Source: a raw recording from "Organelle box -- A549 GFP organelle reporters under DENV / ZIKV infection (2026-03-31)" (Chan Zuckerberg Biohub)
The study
Live A549 human lung adenocarcinoma cells, each well carrying one GFP-tagged organelle marker, were imaged in 3D every 6 h under four conditions: two uninfected replicate wells, one Dengue-infected and one Zika-infected. The collection pairs organelle reporters with label-free phase across these conditions. For this marker there are 18 uninfected, 9 Dengue and 9 Zika fields.

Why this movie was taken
It is one field of uninfected control well A1, a reference for infected wells C1 and D1. Left panel: GFP-tagged SEC61B, an endoplasmic reticulum marker, as the archive's maximum projection, which may not span the cells' whole depth. Right panel: label-free phase of the same field, one plane, reconstructed from brightfield. Spinning-disk confocal; 0.352 µm per pixel. There are only 4 frames, at 0, 6, 12 and 18 h after the first frame, so cells can move, divide or detach unseen between frames. GFP is reduced in size and shown with gamma 0.7 and fixed contrast; the brightest parts can saturate. Bleaching, drift and focus were not corrected. The archive's predicted nucleus and membrane channels are not shown. Fields of one well may overlap and are not independent replicates. The field was not chosen for any event.

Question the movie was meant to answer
Without virus, what do the cells and their SEC61B signal look like over 18 h, and what, if anything, changes between frames?

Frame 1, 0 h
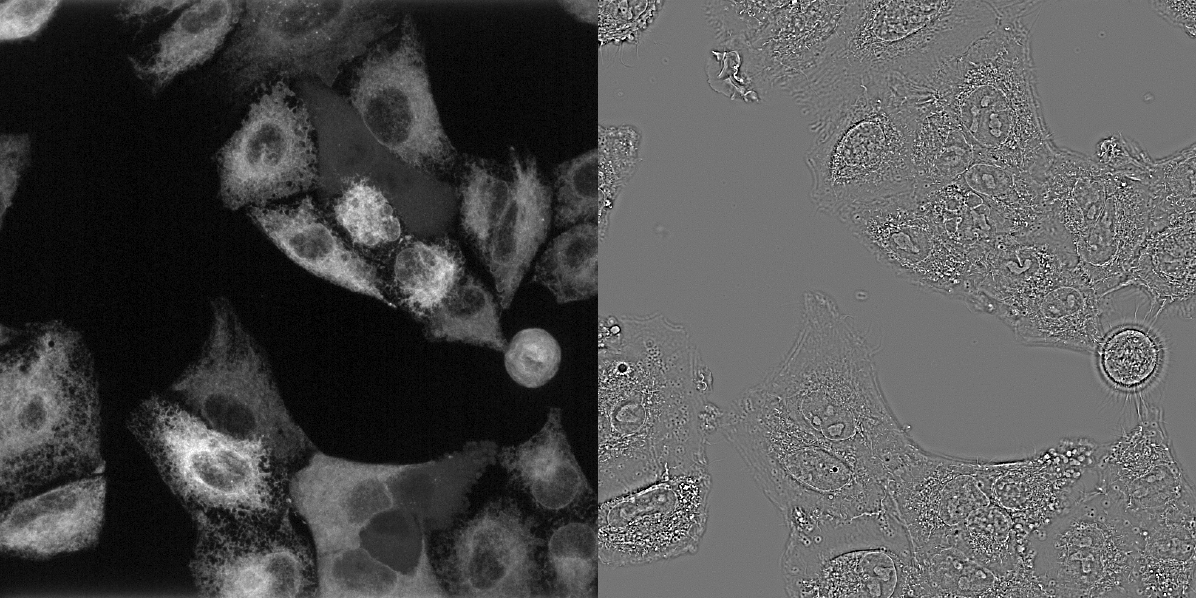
These A549 lung adenocarcinoma cells carry GFP on SEC61B, the tail-anchored beta subunit of the Sec61 translocon, through which newly made secretory and membrane proteins enter the endoplasmic reticulum (ER). The ER is one continuous membrane, running from the nuclear envelope through dense perinuclear sheets into peripheral tubules. Dengue and Zika are known to build replication compartments from ER membrane, so this uninfected field asks how much the ER and its cells vary without virus.

The cells are attached and spread in islands with open substrate between them, leaving room to migrate and divide. In the close-up, the brightest cell has a SEC61B-marked nuclear rim, dense perinuclear ER and a lacy network thinning toward its edge, as expected of an intact interphase ER. Its neighbour is much dimmer, so reporter level already differs between uninfected cells. Two compact bright cells in the central island already have rim-marked nuclear lobes or a partition. A few cells show only a dim, featureless signal in which the nucleus is barely darker than the cytoplasm. All sit at nearly the same level, so they probably lack the reporter and show autofluorescence, though a little soluble GFP is possible.

One cell has rounded up to about 20 µm across, with thin fibres still tethering it to its surroundings in phase and no interphase nuclear outline. It is probably in mitosis, but chromosomes are unlabelled and early detachment remains possible.

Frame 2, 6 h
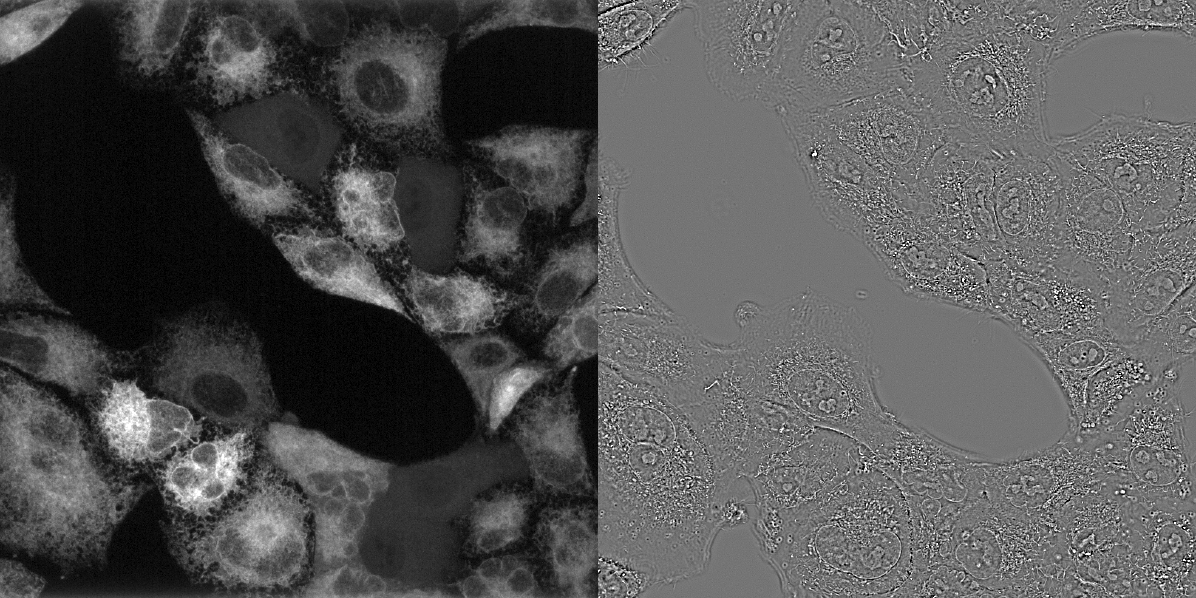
Over these six hours the cells have migrated and spread, closing the gap between the left-hand cells and the neighbouring lower island. A speck on open substrate holds its place, so this is mostly cell movement rather than stage drift.

Where the brightest cell lay, two similarly bright, more compact cells now sit side by side. They are probably its daughters, since division would share out its SEC61B-marked ER, but mitosis fell between frames and an arriving neighbour is possible. Both have rebuilt or kept a nuclear rim and reticular ER. One nucleus has a rim-marked fold; the other cell has three nuclear profiles, either lobes or separate nuclei, perhaps from faulty chromosome segregation. Such irregularity therefore occurs without virus.

The rounded cell is gone from view as a sphere. A compact bright cell nearby could be it or a daughter respreading, though detachment remains possible. Smooth-signal cells persist, so that pattern is not just a brief state.

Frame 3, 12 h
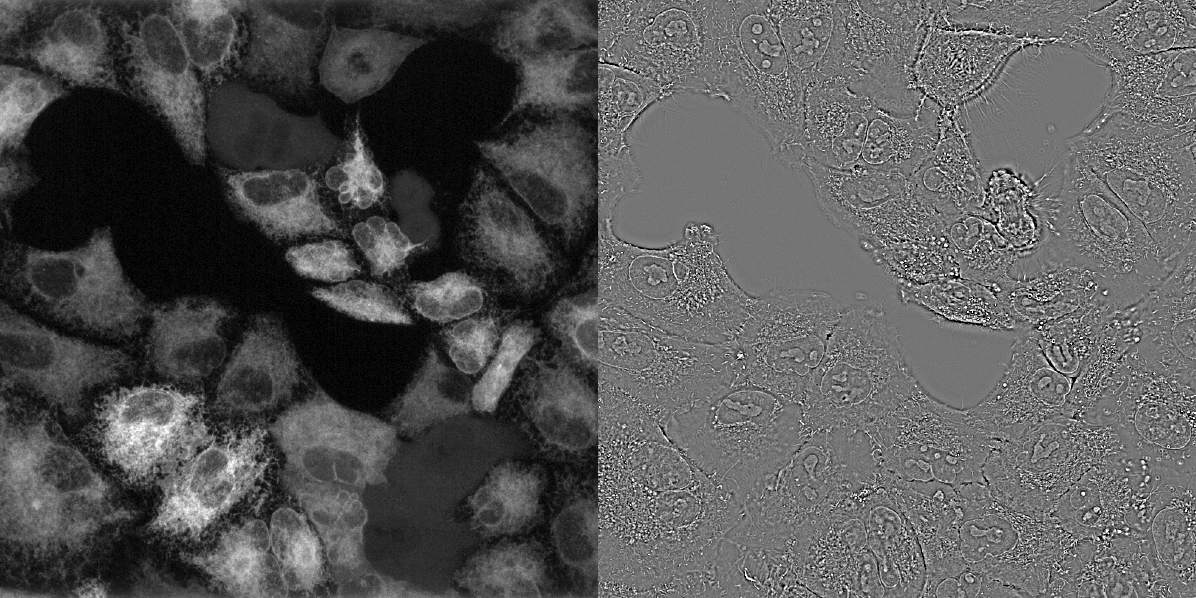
Without virus, the cells keep dividing, and division reshapes both the ER and the sheet. In the central group a smooth-signal cell, spread and with one nucleus at 6 h, has drawn in to a two-lobed body about 26 µm long. It is pinched at its middle, ragged in phase and fringed with retraction fibres, with no nuclear outline. It is probably splitting into daughters, although a dying, blebbing cell is not excluded. Bordering the same gap, another cell has pulled back on retraction fibres. Its nuclear outline and nucleoli have gone from phase, and SEC61B surrounds an irregular clear centre instead of marking a rim, so it is probably entering mitosis, when the envelope merges into the ER. These two retractions probably helped open the gap that now reaches in among the compact central cells. In a further smooth-signal cell two nuclei abut where one lay before: new daughters, or one binucleate cell.

The two brightest cells have spread, and their SEC61B networks reach out in a wider lacy fringe. The three nuclear profiles in one of them have given way to a single elongated, indented nucleus. This favours lobes of one nucleus over the separate nuclei I raised earlier, and fits daughters respreading after division, though mitosis was never seen. Two dim cells now sit where one larger dim cell was, probably another division. Beside the brightest cells, multilobed nuclei with rim-marked partitions persist, so not all irregularity is transient.

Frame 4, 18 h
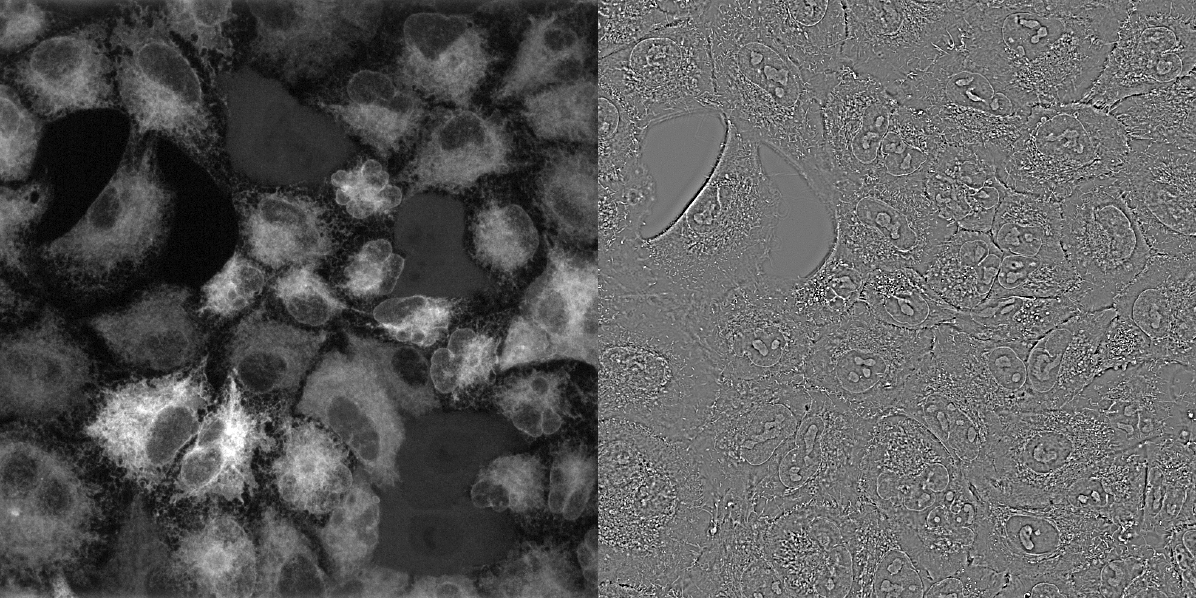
Without virus, the A549 cells have nearly completed a continuous sheet. They have spread and migrated over most of the open substrate, which now makes up under 5% of the field, and one cell stretches across the largest remaining gap, leaving only curved openings on either side.

New cells from division have probably helped. Where the pinched smooth-signal body lay, a broad smooth-signal area now holds two nuclei side by side in phase, each with nucleoli, where a single nucleus was outlined at 6 h. This strongly favours completed division over death, although an arriving neighbour or a binucleate cell is possible. In other epithelial cells, daughters respread along retraction fibres into their mother's footprint (PMC7614879), which fits the closed gap. The retracting cell beside that gap is no longer visible as such, and interphase cells with nuclear rims fill the area.

Some compact central cells have regained lacy ER fringes, so their contraction was at least partly reversible, but others remain compact around strongly lobed nuclei. The two brightest cells remain side by side, their ER drawn into pointed extensions. One nucleus is smoothly oval; the other again shows two rim-bounded profiles, so its single outline at 12 h did not mark lasting recovery. Probably the lobes shift as the cell is squeezed and reshaped: in other epithelial cells nuclear folds come and go at low density and become more frequent and stable with crowding (PMC13650492). Multilobed nuclei are thus part of the uninfected baseline.

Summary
SEC61B-GFP marks the ER membrane, where secretory and membrane proteins are made. The ER is continuous with the nuclear envelope, so its shape follows the cell and nucleus. At 0 h, uninfected A549 cells formed islands. Most had nuclear rims, dense perinuclear ER and lacy edges; one cell was rounded. By 6 h the cells had spread across some of the gaps, the rounded cell was no longer visible as a sphere, and two bright cells lay where one had been, probably after division. By 12 h this pair had spread, two dim cells probably reflected another division, and a smooth-signal central cell had become a two-lobed, pinched body on retraction fibres, while another cell had retracted and lost its nuclear outline; both were probably dividing. By 18 h two nuclei lay where the pinched body had been, some central cells had regained lacy ER, and a nearly continuous sheet left two small openings. The network was thus repeatedly reshaped without visible loss of its overall organisation. Division with respreading is the likely driver along with migration, but six-hour gaps hide most of mitosis and leave cell identity uncertain.

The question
The movie answers partly. All four frames show that most uninfected cells keep reticular, perinuclear SEC61B signal while its brightness and extent vary widely between cells. The main change is spreading towards confluence: open substrate falls from about a third of the field at 0 h to under 5% at 18 h. The 6, 12 and 18 h frames together give the best evidence of division, one nucleus followed by a pinched body and then two nuclei. Dim smooth signal and lobed nuclei are present from the first frame. Lobed nuclei also occur in other uninfected fields, including the second control well, and a smooth cell of the same brightness in another field of this well, so neither feature alone indicates infection. No death is established. One field cannot give rates or well-to-well variation, and uncorrected bleaching and focus, saturation and a projection limit intensity comparisons. It cannot show what virus changes.

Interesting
First, several nuclei have SEC61B-marked lobes or partitions, often in compact cells, and one bright cell's profile probably changed from three to one to two. Crowding is a good candidate, since nuclear folds increase with density in other epithelial cells (PMC13650492); aneuploidy, faulty mitosis or the reporter could also contribute. I am confident of the irregular shapes, not the cause. DNA and lamin labels, faster 3D imaging and untagged A549 cells would test it.

Second, some cells keep a dim, smooth signal that barely distinguishes nucleus from cytoplasm and stays at nearly the same level in every such cell and frame, while reporter-bearing cells vary widely. Cells that lack or have lost the reporter and show only autofluorescence are the likeliest explanation; a little soluble, perhaps cleaved GFP is the alternative. I am moderately sure. Imaging untagged A549 cells at the same settings, a GFP immunoblot and spectral imaging would distinguish them.

Third, the smooth state seems to pass through division: the central smooth cell's one nucleus at 6 h is followed by two nuclei in equally smooth cytoplasm at 18 h. Another smooth cell goes from one nucleus to two abutting nuclei between 6 and 12 h. This would fit a heritable lack of expression. I hold it moderately, since overlap, migration or a binucleate cell could mimic it. Tracking every few minutes, or sorting and regrowing these cells, would test it.

